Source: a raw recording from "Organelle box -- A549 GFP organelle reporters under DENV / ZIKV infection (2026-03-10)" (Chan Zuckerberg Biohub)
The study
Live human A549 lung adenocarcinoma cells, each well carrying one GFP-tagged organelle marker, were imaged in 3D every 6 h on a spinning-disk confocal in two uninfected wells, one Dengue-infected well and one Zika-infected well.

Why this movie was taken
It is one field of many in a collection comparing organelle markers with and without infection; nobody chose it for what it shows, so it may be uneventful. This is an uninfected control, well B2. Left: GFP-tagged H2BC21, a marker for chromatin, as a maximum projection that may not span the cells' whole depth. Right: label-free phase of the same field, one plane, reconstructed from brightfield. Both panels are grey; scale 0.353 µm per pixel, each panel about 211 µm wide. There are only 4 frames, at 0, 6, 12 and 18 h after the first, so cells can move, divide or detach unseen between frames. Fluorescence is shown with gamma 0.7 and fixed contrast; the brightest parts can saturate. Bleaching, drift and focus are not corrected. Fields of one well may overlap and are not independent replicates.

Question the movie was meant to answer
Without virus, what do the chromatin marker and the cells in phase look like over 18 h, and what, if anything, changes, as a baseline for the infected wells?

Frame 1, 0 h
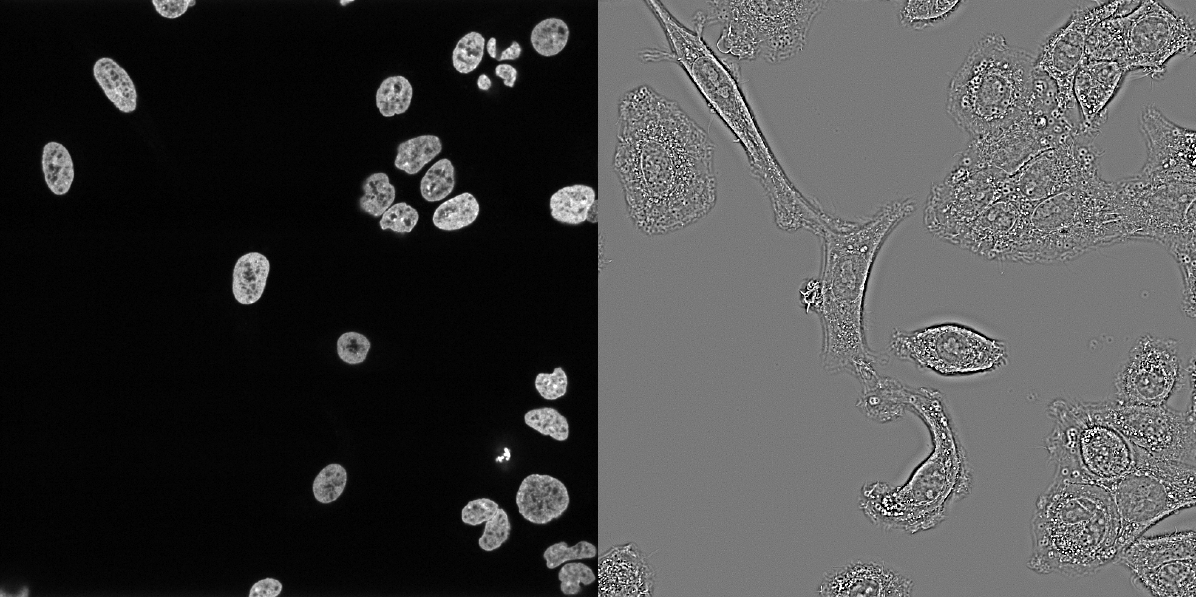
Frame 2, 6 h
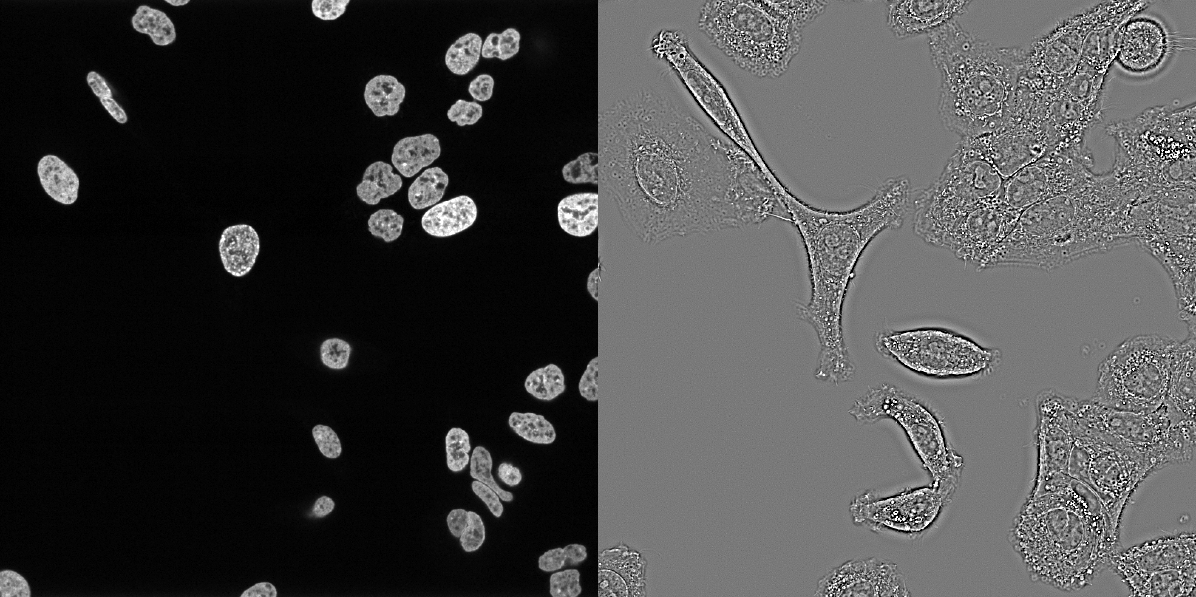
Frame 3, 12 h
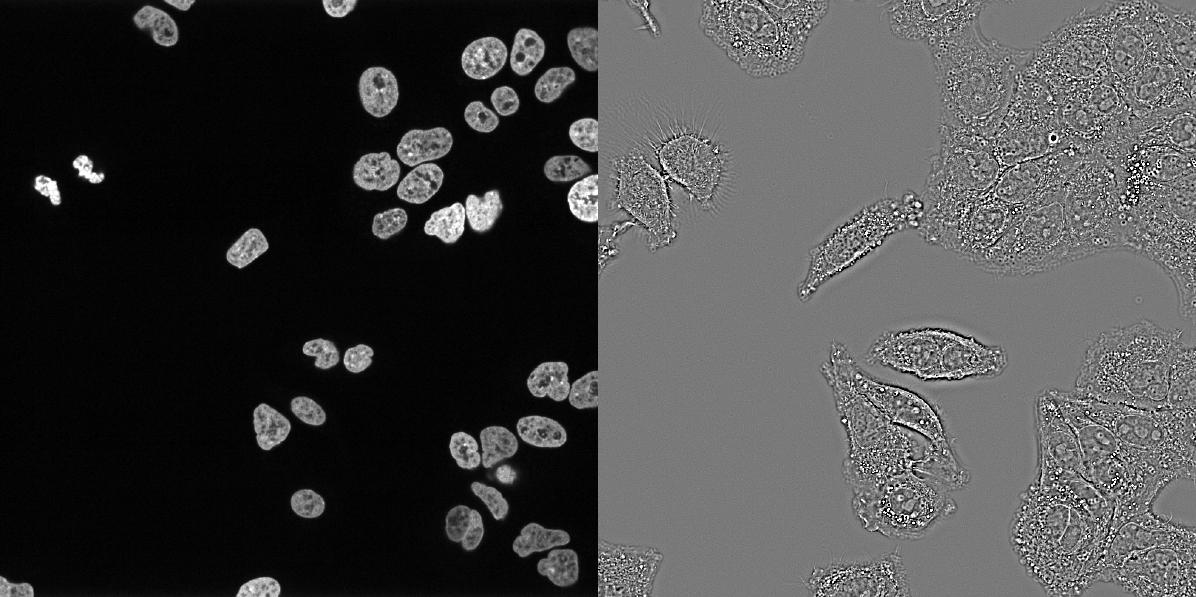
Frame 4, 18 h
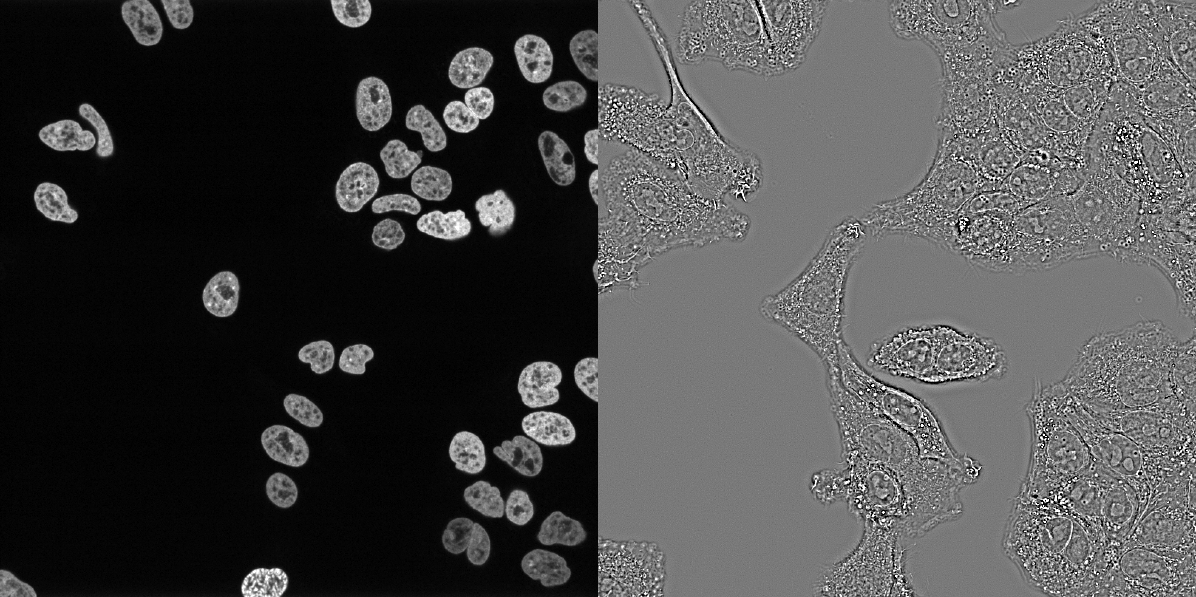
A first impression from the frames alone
An unspread, nearly stationary cell goes from one nucleus to two within one outline, and the nuclei keep outward-facing notches. Seen: this cell has one small round nucleus at 0 and 6 h and two indented nuclei at 12 and 18 h. No furrow is visible, and the cell barely changes shape or place while other single cells spread or move. The two notches face mainly away from the sister nucleus and persist for 6 h. Known: telophase chromatin can curve around the spindle pole, leaving a pole-side indentation. Inference: the nucleus divided but cytokinesis failed or abscission is delayed, and the notches may be a lasting imprint of spindle geometry or centrosome position. Poor spreading may matter, because adhesion and traction help complete cytokinesis in many adherent cells. This would be spontaneous binucleation in an uninfected well.

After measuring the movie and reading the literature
One compact cell ends with two notched nuclei
In an uninfected well, one compact, nearly stationary cancer cell went from one nucleus to two within what looks like one outline, but six-hour sampling and a single phase plane cannot show whether it failed to split or whether two daughter cells stayed pressed together.

What cannot be tested comes first: there is no membrane, midbody or centrosome signal, only one phase plane and 6 h sampling, so neither cytokinesis failure nor a centrosome-made notch can be shown.

Seen: one thick, spindle-shaped A549 cell in an uninfected field has one small round nucleus at 0 and 6 h and two at 12 and 18 h, within one apparent outline. This is one cell; none of five other movies shows the sequence. The two nuclei match within about 3% in signal, though 12% of pairs in the frame match within 7%. An unseen mitosis is the natural inference. Against it, total signal doubles rather than splits, whereas one other division rose only 1.2-fold; a maximum projection under-counts a thick nucleus, but that was not tested, so an overlying or fused cell keeps a small probability.

Did cytokinesis fail? By eye there is no cleft and no line from rim to rim. But my width measurement largely filled the clefts of two pairs that are plainly divided, so its negative result carries little weight. In the same well a pair visibly cleft at 12 h has no visible border at 18 h. Either it pressed back together or its furrow regressed; phase cannot tell, and the same holds here. I put binucleation and hidden-interface daughters at about 45% each. A compact cell in a Dengue well also has two nuclei, of unfilmed origin.

The notches were described too simply. The left one becomes shallower (2.3 to 1.3 um) from 12 to 18 h; the right one is weak at 12 h and clear only at 18 h. A telophase imprint should fade, so the right nucleus speaks against it, unless tilt in projection changed its appearance. Outward notches also occur elsewhere: 26 of 45 notched nuclei in sister-like pairs versus 20 of 63 in close dissimilar pairs (p = 0.010), but the excess is not significant against other close nuclei (13 of 34, p = 0.11), is absent above 2 um, and is not seen in the two infected movies (3 of 11). Pairs are inferred and not independent.

Nearest known work: human hepatocyte organoid cells filmed becoming binucleate by furrow regression (PMC11090133); adhesion-dependent failure in fibroblasts (PMC4571092). Ras-transformed cells can divide detached (PMC6702736), which weakens poor spreading as a cause in KRAS-mutant A549. Bending of chromatin around spindle poles is reported under Aurora A inhibition (PMC12669695). What remains is one unresolved example of known behaviours; the z-stack, if checked, might settle the boundary.

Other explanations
1. Completed or abscission-delayed division with unresolved interface: about 45% overall, for and against as above.
2. Second cell on top, or fusion: about 8%. For: signal doubling. Against: near-identical nuclei, no second outline, area only 13% larger at 12 h.
3. Two nuclei stacked in z from the start: about 2%. Against: one envelope and one nucleolar region in phase at 0 h.
Notch causes, none tested: (a) telophase pole imprint or centrosome; (b) organelles or Golgi pressing; (c) flattening between neighbours; (d) nucleus rotation or tilt seen in projection. For (a)/(b): phase texture beside the left notch at 12 h is raised (local SD about 75 vs 49-56 over most of the contour). Against: the right nucleus and 18 h are inconsistent, and the right notch deepens with time, unlike a fading imprint.

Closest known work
Nearest, PMC11090133 (passages read): human hepatocyte organoid cells become binucleate by late furrow regression, filmed with a membrane marker. Same: one mononucleate human cell gives two nuclei. Differs: cell type; failure was shown there, not here.
PMC4571092 (passages read): fibroblasts on soft matrix or lacking beta1 integrin become binucleate after bridge formation. Same: poor adhesion and binucleation. Differs: primary cells, imposed condition, counted.
PMC6702736 (passages read): detached cells stall late in cytokinesis, some regress; Ras-transformed ones divide detached. A549 has mutant KRAS (established knowledge), which weakens the adhesion idea.
PMC12669695 (passages read): chromatin bends around spindle poles and nuclei are misshapen when Aurora A is inhibited in HeLa. Same: pole-side bending. Differs: inhibition, poles marked, earlier times.
Search openings only, not opened: PMC5823655, PMC5058720, PMC9791049, PMC4350100.
Left as new: at most one unresolved A549 example.

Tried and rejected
Outline width as test for a furrow: failed positive control; my earlier statement that other compact neighbours show a cleft is withdrawn, since only one of two gaps shows a shallow dip.
Phase line scans at the gap: dominated by nuclear edges and granules.
Integrated signal as DNA content: unusable in max projection.
Phase texture in notches: inconsistent.
18 h outline area: segmentation merged.
Poor spreading versus binucleation: 1 case plus 1 already binucleate-looking cell in a DENV well; no rate testable.

